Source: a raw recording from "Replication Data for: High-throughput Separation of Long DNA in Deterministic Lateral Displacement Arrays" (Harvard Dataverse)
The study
The authors drive stained DNA by pressure through PDMS micropillar arrays (deterministic lateral displacement), where particles above a critical size should be shifted sideways row by row while smaller ones follow the flow. They test how DNA length, concentration, flow speed and array geometry affect lateral position.

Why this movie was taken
It is one of a series at several pressures comparing two devices with similar nominal critical diameters but different row shifts (1/50 in device 1, 1/20 in device 2). This is device 2 at a listed 10 mbar, about 170 µm/s mean speed in the gaps (inferred). Purified phage T4 DNA (166 kbp, 2.3 µg/mL, 0.9x TE plus Pluronic, 22 °C); no cells. Grey is widefield fluorescence of YOYO-stained DNA; pillars (pitch about 12 µm) are unstained. Outlet region; flow bottom to top (inferred). Sample enters along one side beside DNA-free buffer; which side is not labelled. 40x, about 0.4 µm/pixel (inferred). 220 consecutive frames, 51.7 ms apart, 54.28 to 65.61 s of a 120 s recording. The 50 ms exposure means moving DNA is motion-blurred (roughly 8 µm per exposure at the mean gap speed). Smoothed 1 px, fixed contrast, gamma 0.7. Flow start time unknown.

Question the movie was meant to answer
Where across the array does T4 DNA travel near the outlet in this device at this pressure?

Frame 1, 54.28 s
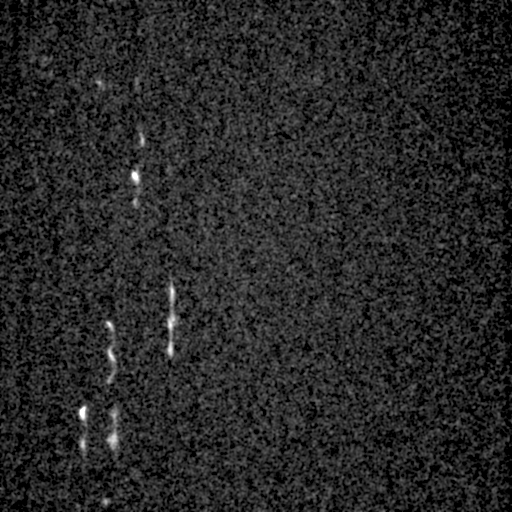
Single T4 DNA molecules are being carried through a forest of unstained micropillars. Each is a 166 kbp double helix, roughly 56 µm long if fully extended but normally a loose coil a few micrometres across; intercalated YOYO makes it fluoresce and somewhat lengthens it. In deterministic lateral displacement, each row is offset by 1/20 of the pitch. A small coil zigzags with the flow, whereas a coil too large for the stream beside a pillar is bumped sideways at each row. DNA complicates this rule because it deforms: shear can stretch it and thin its effective width. The experiment asks where this competition leaves T4 DNA near the outlet at 10 mbar.

Now the DNA is sparse and confined to one side of the field, leaving most of the array without detectable molecules. Several signals are long, thin and aligned with flow, longer than the roughly 8 µm of expected blur, so these molecules are probably extended, although closely following molecules could look similar. Their beaded brightness, at fairly regular intervals, may reflect slowing or bunching between pillar rows; compact spots suggest more coiled molecules or fragments. Because the sample's entry side is unlabelled, this position alone cannot distinguish displacement from simply following the flow.

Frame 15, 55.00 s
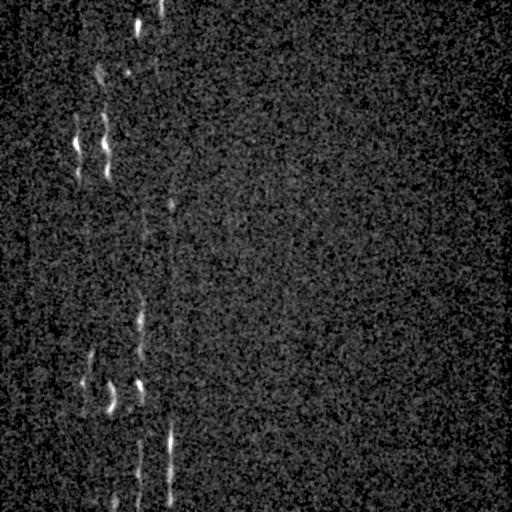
The T4 molecules travel in file along a few neighbouring lanes, each the gap between two pillar columns, and new arrivals from upstream enter these same lanes, so the DNA stream keeps its position across the array. With lanes about 11 µm apart, a molecule in the outermost occupied lane on the array-interior side covered roughly 200 µm/s, about twice as fast as DNA nearer the edge. The slight drift toward the near side only follows the lean of the pillar columns. Bumped DNA would stay between the same columns like this, but a zigzagging molecule also would between sidesteps.

That same molecule began stretched, gathered into a bright compact mass with thin tails at the last rows, then opened into an arch as it left them. The array ends here: the averaged background outlines the last pillars and, beyond them, straight walled channels about 12 µm wide, each fed by two lanes. Flow should slow in these wider channels, so a molecule's rear can catch its front, and this one and a neighbour duly slowed. Other strands weave with pillar-scale bends, supporting extension, although two followers in one lane became hard to separate.

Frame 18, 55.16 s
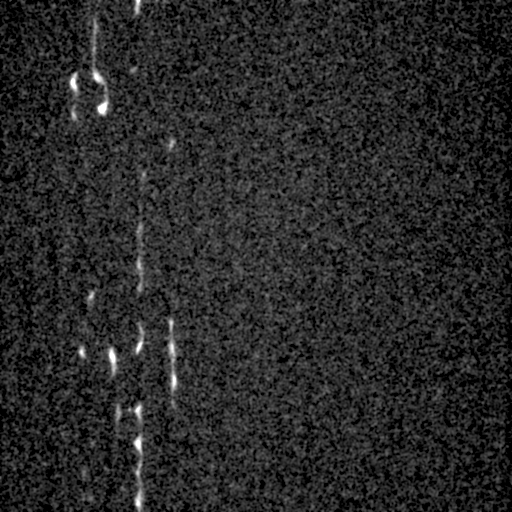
The pillar flow keeps reshaping T4 molecules while each stays in its lane, and their speeds differ widely. With lanes about 11 µm apart, the extended molecule in the outermost lane on the array-interior side ran at roughly 240 µm/s with almost constant length. Compact neighbours managed only about 90–110 µm/s, probably because they passed nearer to pillar surfaces, where flow is slower.

One of those, bent into a crescent as if following a pillar, became a bright compact mass within one frame, then lengthened again. T4 DNA typically recoils over about a second, so flow decelerating between rows probably compressed it. At the array's end, DNA in the two lanes nearest the edge passes either side of the same last pillar and turns toward the channel they share. The front of one is already drawn down that channel as a thin strand while its bright rear is still among the pillars.

Two faint spots barely moved, suggesting stuck fragments; one sits against the end of a channel wall. In the next channel, a compact molecule crawls at about 50–60 µm/s while the new strand advances faster. Both are beyond the pillars, so this contrast probably reflects distance from the channel walls.

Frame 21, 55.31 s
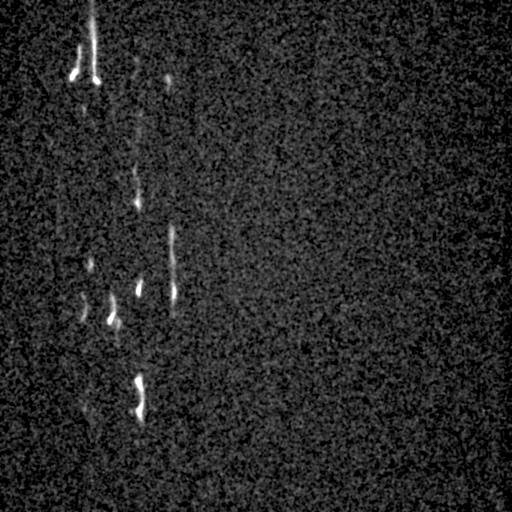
Pillar rows impose a rhythm on the slower T4 molecules. Two compact ones alternate between crescent and bright spot frame by frame, each cycle carrying them about 12–15 µm, roughly one row. They probably speed up around each pillar and slow between rows. This weakens my earlier claim of compression and re-lengthening, because a coil rounding a pillar during the 50 ms exposure could itself blur into a crescent.

Speed still depends on the path within a gap: a faint molecule at about 220 µm/s has nearly caught a brighter one averaging about 100 µm/s, only 2–3 µm to its side. Nearer the inlet, the bright DNA chain shortened from over 40 to about 20 µm as its rear outran its front, through either contraction or followers catching up.

Beyond the last row, the strand drawn down the outlet channel straightened and brightened while its rear lagged, still bent around the last pillar it had passed. Its neighbour from the edge lane entered the same channel beside it. The DNA remains in the same lanes across the array.

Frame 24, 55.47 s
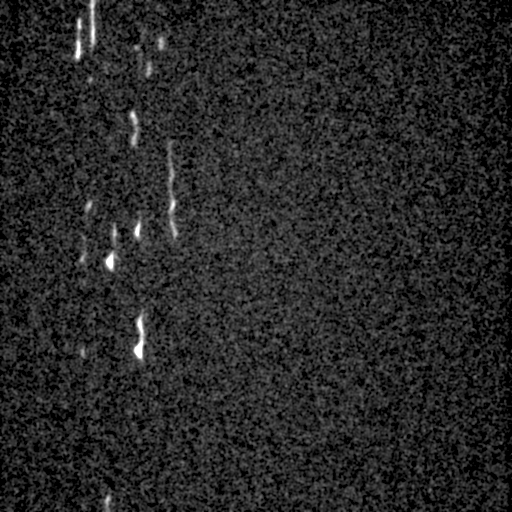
Pillar-gap flow now sorts T4 molecules by speed without visibly changing their lanes. The faint molecule that was catching the brighter one passed it a few micrometres to its side, at about 250 versus 125 µm/s, direct evidence that speed depends on a molecule's path within the gap.

The compact molecule in the neighbouring lane regained its shape after about two rows (24 µm), supporting a rhythm set by the pillars; my frame-by-frame alternation was too regular. The bright chain kept roughly 20 µm length while its mass shifted, so its parts are probably linked, though close followers remain possible.

Farther downstream, an extended molecule gathered into a compact spot as it slowed, then bent into a crescent, perhaps because its rear caught up with a front slowed near a pillar.

In the outlet channel, the long strand lost its hooked rear, which accelerated from about 40 to 160 µm/s as it came off the last pillar and joined the faster stream. Its neighbour stayed slower beside it. A newcomer entered within the same occupied band.

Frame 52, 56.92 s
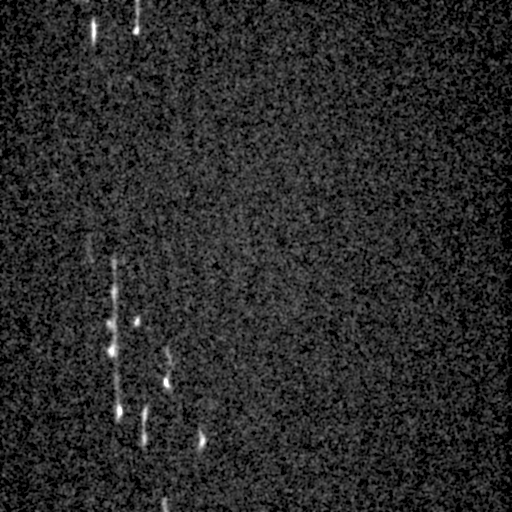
Flow has swept most of the earlier T4 molecules out, and after a sparse spell a denser group arrives from upstream. Uneven arrival could be chance or pulsed supply. The DNA keeps to the same side, although one compact molecule now occupies a lane about 12 µm farther toward the array interior; one molecule cannot establish displacement.

The newcomer at 55.47 s crossed the field at about 130–140 µm/s; its 6–7 µm of sideways drift includes the turn into its outlet channel. A faster molecule, at about 240 µm/s among the pillars, caught a bright one already crawling in the next outlet channel, then slowed and moved on beside it. The pair therefore shows that DNA slows on leaving the pillars, rather than a difference of path within a gap.

The bright 20 µm chain opened into two masses with a dark gap, so my earlier reading of linked parts now looks less likely than close followers.

Upstream, a beaded file stretches about 70 µm, near the limit for one YOYO-lengthened T4 molecule. Compact masses sit just beside the thin strand, so it is probably several molecules, with extended DNA passing slower coils.

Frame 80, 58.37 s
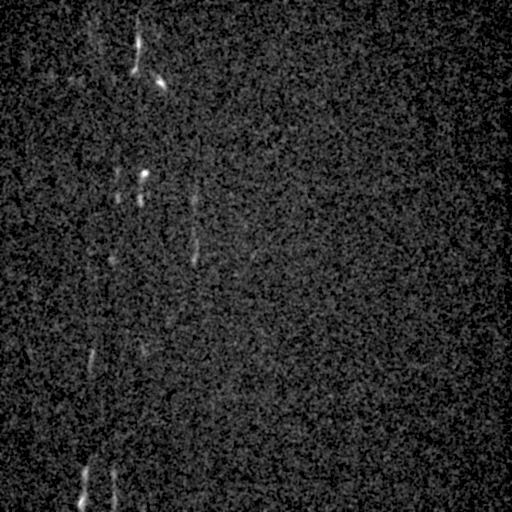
The pillar flow breaks up the dense T4 group and carries most of it out, so supply is patchy again. The 70 µm file separated into several strands and compact masses moving at different speeds, confirming more than one molecule.

The interior-lane molecule crossed about 175 µm at roughly 150 µm/s and never left the gap between its two pillar columns, its few micrometres of drift matching the columns' own lean. Bumping would keep a molecule beside the same columns like this; a zigzagging one should step across about once in 20 rows. With some 14 rows in view, one path cannot decide. A second, fainter molecule follows the same lane, lengthening from about 20 to 36 µm. That lane is therefore a repeated, though rare, path.

One mass briefly appeared as two bright arms about 5 µm apart. The pillars are about 10 µm across, so it did not encircle one; a coil opening in the wider pocket between rows, or two molecules side by side, fits better.

At the end of the array, DNA in several lanes became bright and compact together and turned sideways as pairs of lanes joined their shared outlet channels. The common level favours slowing beyond the last row over local snags.

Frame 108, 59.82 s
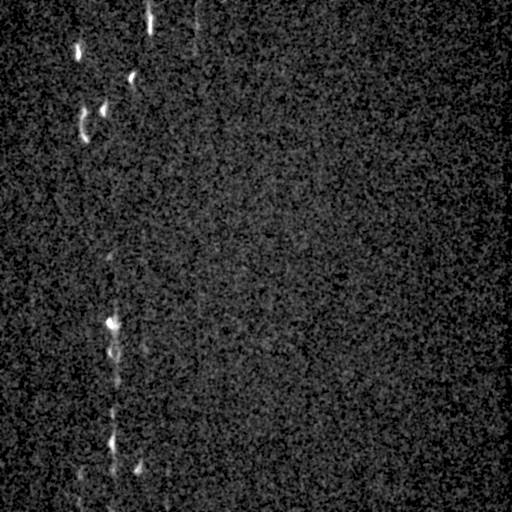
The T4 molecules bunch and slow as they leave the pillars, then stretch again in the outlet channels. The faint interior-lane molecule, about 36 µm long, travelled at about 140 µm/s, gathered into a bright mass just past the last row, then advanced at less than 40 µm/s. It was probably held there, because a strand was drawn down the channel while its hooked rear stayed in place for about half a second. In a lane on the other side of the stream, a roughly 30 µm strand's front stalled while its rear caught up, making a compact mass that crept on at about 45 µm/s. Because this recurs at the same level along several lanes, where the pillars give way to wider walled channels, slower flow there explains it better than pillar drag, with snagging added for the interior molecule.

Upstream, a slow mass moving at about 85 µm/s heads a new file about 75 µm long, probably several molecules. A small loop within it is narrower than a pillar, suggesting overlapping molecules or a coil opening between rows. One very dim spot, perhaps a fragment, crossed in the lane beyond the interior one; no bright DNA lies farther inside.

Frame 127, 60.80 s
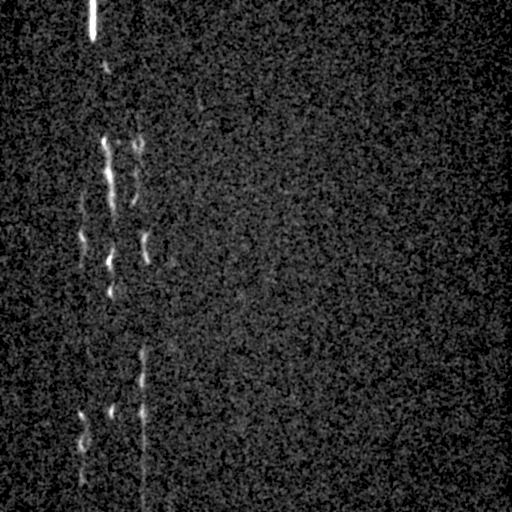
The pillar flow lets a fast T4 molecule catch a slow one, so DNA piles up in a lane and then stretches again at the outlet. The slow mass heading the 75 µm file crept at about 80 µm/s while a mass behind it closed at about 165 µm/s, coming to within one row before the two became hard to separate. The combined mass compacted at the last pillar row, then left as a bright streak more than 15 µm long, displaced about 5–7 µm toward the near side of its lane. Earlier DNA in this lane gathered and veered at the same place, because that is the way into the channel it shares with the near-edge lane.

Another dense group followed at about 140 µm/s, mainly in three neighbouring lanes; its roughly 67 µm beaded file probably holds several molecules. Loops about 5 µm wide appear in two lanes; being narrower than a pillar, they probably come from overlap or from coils opening between rows. Only very dim DNA, perhaps fragments, lies farther inside, so the main stream has not shifted inward.

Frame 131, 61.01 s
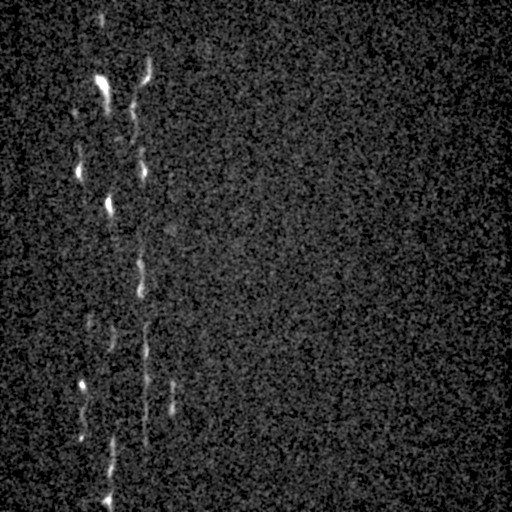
The outlet flow compresses arriving T4 DNA and turns it into shared channels. In the middle lane, a strand about 32 µm long shortened to about 16 µm and brightened as its rear, at about 190 µm/s, outran a front moving at about 115 µm/s. This fits slowing at the end of the pillars. Its front turned toward the near side, while DNA in the adjacent lane turned 5–6 µm inward at nearly the same level. These two lanes lie either side of a channel wall that begins just past the last row, so each turns away from it into its own channel. The opposite turns are set by this exit geometry and say nothing about bumping inside the array.

Behind them, a faster mass joined a slower one in the middle lane. The beaded file meanwhile split into pieces about 20 and 50 µm long, confirming at least two molecules.

A molecule entered the innermost of the four regular lanes at roughly 220–240 µm/s and kept its lane. This lane already carried DNA at the start, and lies one lane short of the rare interior path.

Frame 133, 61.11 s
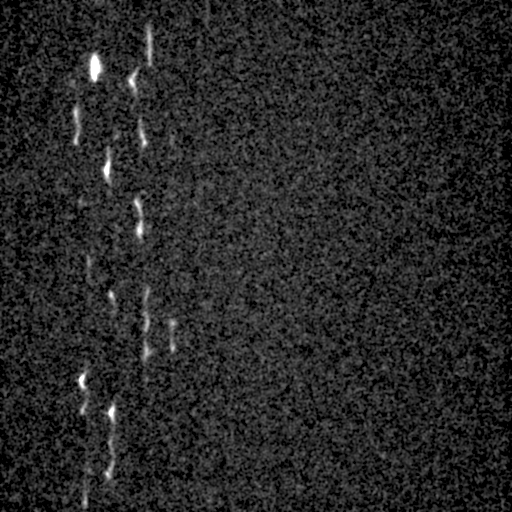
The flow now packs and re-extends T4 DNA at the outlet within about 0.1 s. In the middle lane, the mass's rear ran at about 200 µm/s into a front moving at 60 µm/s, making a bright clump about 7 µm across at the mouth of the outlet channel. Its front then sped up and it lengthened along the flow, although blur adds to this. In the adjacent lane, the strand that had turned inward straightened and left along its channel, and the DNA behind it bent inward close to the same place. Each lane repeats its own turn because the wall between the channels fixes the flow path.

Local holding also occurs well upstream: in the near-edge lane, a compact head moved only about 2 µm while its tail closed in at about 100 µm/s, probably because the head caught on a pillar. The beaded file's two pieces moved farther apart, and the rear one shortened from about 50 to 30–37 µm.

The molecule in the innermost regular lane, moving at about 240 µm/s, covered two rows without visible sideways drift.

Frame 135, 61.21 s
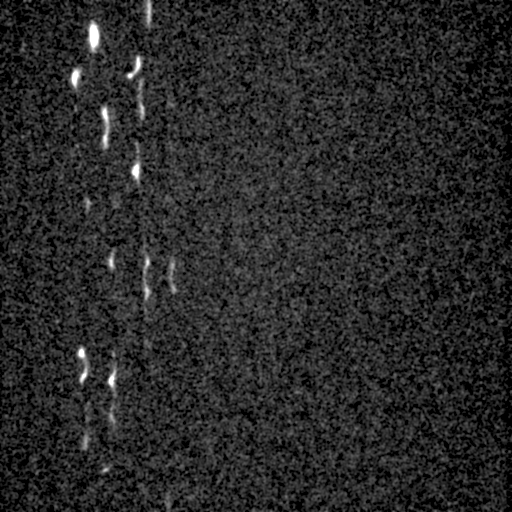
The pillar rows hold T4 molecules briefly and release them one row at a time, while the outlet again compresses arriving DNA. In the near-edge lane, a strand's front slowed from about 250 to 50 µm/s beyond the last row as its rear kept near 220 µm/s, shortening it from about 17 to 9 µm, so this lane shares the slowing at the array's end. In the adjacent lane, the rear bead barely moved at the end of a channel wall while the front was drawn inward into a hook, suggesting snagging on the wall adds to the fixed flow path. The middle-lane clump leaves at about 120 µm/s, keeping its shape.

Upstream, the near-edge head I called caught was held only briefly: DNA reached one row (about 12 µm) ahead, then massed there. In the neighbouring lane, a strand moved on while its rear spot stayed within about 2 µm, probably a separate molecule or fragment caught on a pillar, though a dim link could remain.

The molecule in the innermost regular lane still runs at about 240 µm/s without sideways drift.

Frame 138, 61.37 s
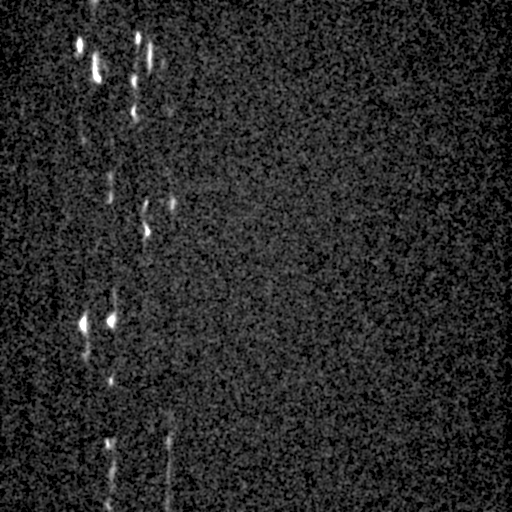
The pillar rows set where T4 DNA gathers, and the outlet again compresses it. In the adjacent lane, one mass opened into two beads about 13 µm apart, which reappeared at nearly the same row positions as the DNA advanced. Some beads therefore probably mark slow spots at each row rather than fixed parts of a molecule. Upstream, two neighbouring lanes gathered DNA at the same row level, and the near-edge mass stepped forward one row after a brief hold.

At the array's end, the middle-lane strand shortened from about 18 to 11 µm as its front turned toward the near side into its channel, repeating the earlier path. In the adjacent lane, the hooked molecule crawled on while its follower swung inward to travel about 5 µm beside it, so DNA from one lane can take two paths across the wider channel.

The front of the molecule in the innermost regular lane slowed sharply, shortening it from about 15 to 7 µm without sideways drift, well before the outlet. Behind it, thin DNA at least 40 µm long entered that lane at about 220 µm/s, so the lane remains in regular use.

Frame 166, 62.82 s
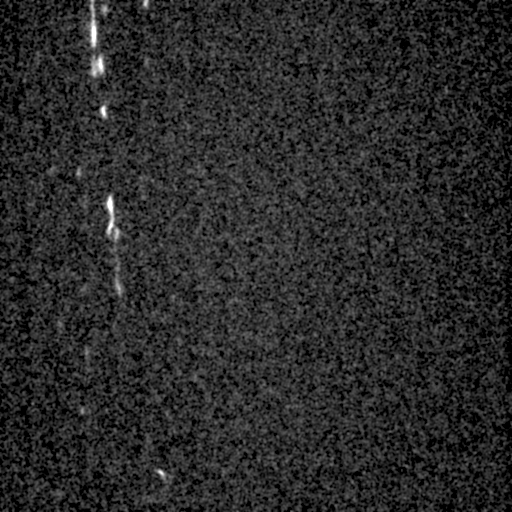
The pillar flow shortens T4 DNA well before the outlet as well as at it. In the interior lane, the thin strand shrank from about 43 to 14 µm while its front slowed from roughly 250 to 90 µm/s, then sped up and stretched again. Its predecessor had slowed at nearly the same distance. Because each row is offset by 1/20 of the pitch, a molecule following the flow probably moves gradually from mid-gap toward a pillar's slower fluid.

A middle-lane file grew to about 145 µm, so it held several molecules; many of its beads lay near one row apart, supporting slow spots at each row. It broke into separate masses, and DNA again turned toward the near side at the outlet. The near-edge mass compacted there to about 6 µm, then lengthened as it left.

Supply is now thin, mostly in one lane. A compact newcomer creeps along the interior side at about 50 µm/s, and no bright DNA has moved farther inward.

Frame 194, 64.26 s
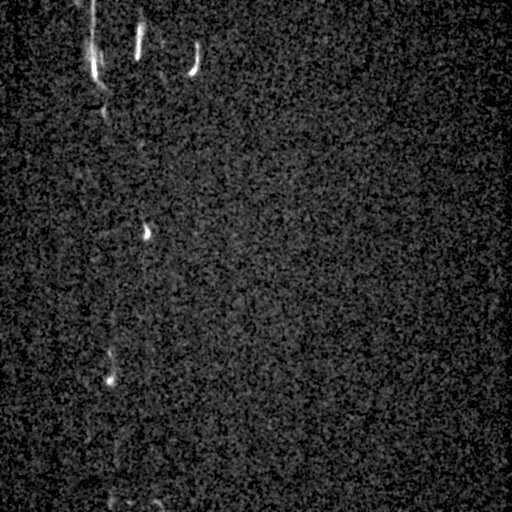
Pillars now catch T4 DNA as well as steer it. The 62.82 s newcomer lay across the upstream face of a pillar, bridging two lanes. A separate strand from upstream passed it in the near-side lane, its rear briefly hooked toward the same pillar, and stretched from about 26 to 46 µm. The draped DNA then thinned into a faint U around the pillar, with an arm trailing down each side, and slid off into the near-side lane by about 63.6 s. This is a hooking collision lasting roughly 0.7 s.

A bright molecule also travels in the rare interior lane, about 12 µm beyond the regular ones, which two molecules used at 56.7–59.8 s, so DNA has not reached a new position. It crossed about 155 µm between the same two pillar columns, its drift of under 3 µm matching their lean, which fits bumping along the columns but does not prove it. It shrank to about 6 µm and lengthened to about 27 µm on the way.

At the end of the array, strands in three lanes slowed, shortened and brightened together. The interior molecule fell from about 190 to 80 µm/s or less, so slowing in the outlet channels extends to this lane.

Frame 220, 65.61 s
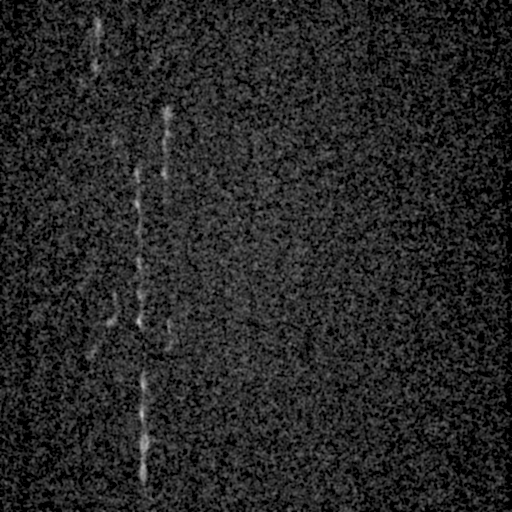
The pillar flow now carries mostly thin, extended T4 DNA along the two innermost regular lanes, after the bright masses slowed and left. The rare-lane molecule crept out at about 45–50 µm/s, reinforcing slower flow in the outlet channels. Two neighbouring molecules near the edge then compacted side by side about 45 µm short of the field's outlet end. The outer one had shortened from about 26 to 11 µm. They passed either side of one last-row pillar, met beyond it as an arch and left together in the channel they share.

Upstream, faint DNA stayed draped against a pillar between the two lanes from about 64.2 to 65.4 s, a second and longer catch, while other strands passed it. In the outer of these lanes, faint DNA lengthened from about 54 to 64 µm as its front ran at 230 µm/s and its rear at 175 µm/s. This approaches one fully extended, YOYO-lengthened molecule, but close followers could look similar. Its beads lie about 12 µm apart, again matching row spacing.

One lane inward, a 30 µm strand travelled about ten rows between the same pillar columns, its roughly 2 µm of drift following their lean. DNA still occupies one side, though its entry position remains unknown.

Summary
Pressure-driven flow carries YOYO-stained T4 DNA through a pillar array whose gaps set each molecule's path, speed and shape. From 54.28 s, sparse DNA occupied lanes about 11–12 µm apart on one side, each lane being the gap between two pillar columns. At 55.47 s, a faster molecule passed a slower one in the same lane. Molecules ran at about 50–250 µm/s, commonly near 150 in the array, probably depending on distance from pillar surfaces. They stretched, compacted within about 0.1 s and lengthened again. Supply was patchy: dense groups arrived by 56.92 and 60.80 s, with sparse spells between. The array ends about 30 µm before the outlet edge of the field, where pairs of lanes enter walled channels about 12 µm wide; there DNA slowed, compacted and turned (55.16–65.3 s). Pillars also caught DNA for longer, once as a U around a pillar (62.9–63.6 s) and once draped for over a second (64.2–65.4 s). A rare fifth lane, one step inside the others, was used from 56.7, 57.7 and 62.9 s, with no lasting inward shift.

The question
Largely answered for position, not for mechanism. About nine-tenths of the bright DNA signal travels in four lanes roughly 30–70 µm from the near edge of the field, most in the second and third, and about 5% in a fifth near 80 µm. In the same device, DNA lay nearer this edge at 100 mbar (roughly 20–45 µm) and mostly far across the array at 1.7 mbar (roughly 80–170 µm), so position depends on pressure. The averaged background shows the pillars. Molecules stayed between the same columns over about 14 rows, apart from those caught on pillars; a zigzagging molecule should step across about once in 20 rows, so this favours bumping along columns. My earlier use of small drift against bumping was wrong. However, the columns fan by 1–2° in view and do not show the designed 2.9° tilt against the outlet walls, and the sample's entry side is unknown, so displacement cannot be calculated. A tracer that follows flow and the entry position would decide.

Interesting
1. Bright beads recur every 12 µm, in the wider pockets between pillar rows, throughout the recording. Slower flow there, rather than fixed parts of each molecule, probably sets them (confident). Millisecond exposures would test this.

2. DNA compacts and turns where the pillars give way to outlet channels, each pair of lanes turning toward the other (55.16, 61.01 and 65.2 s). Shape and sideways position measured there misrepresent the array (confident). Measurements should stop before the last row.

3. DNA sometimes hooks around a pillar and straddles two lanes, which could slow it and let it change lane (moderately confident; two clear cases). The 5 µm loops at 60.80 s are narrower than a pillar, so they are not hooks. Dilute two-colour T4 would separate single molecules from followers, and shorter DNA would show whether hooking depends on length.

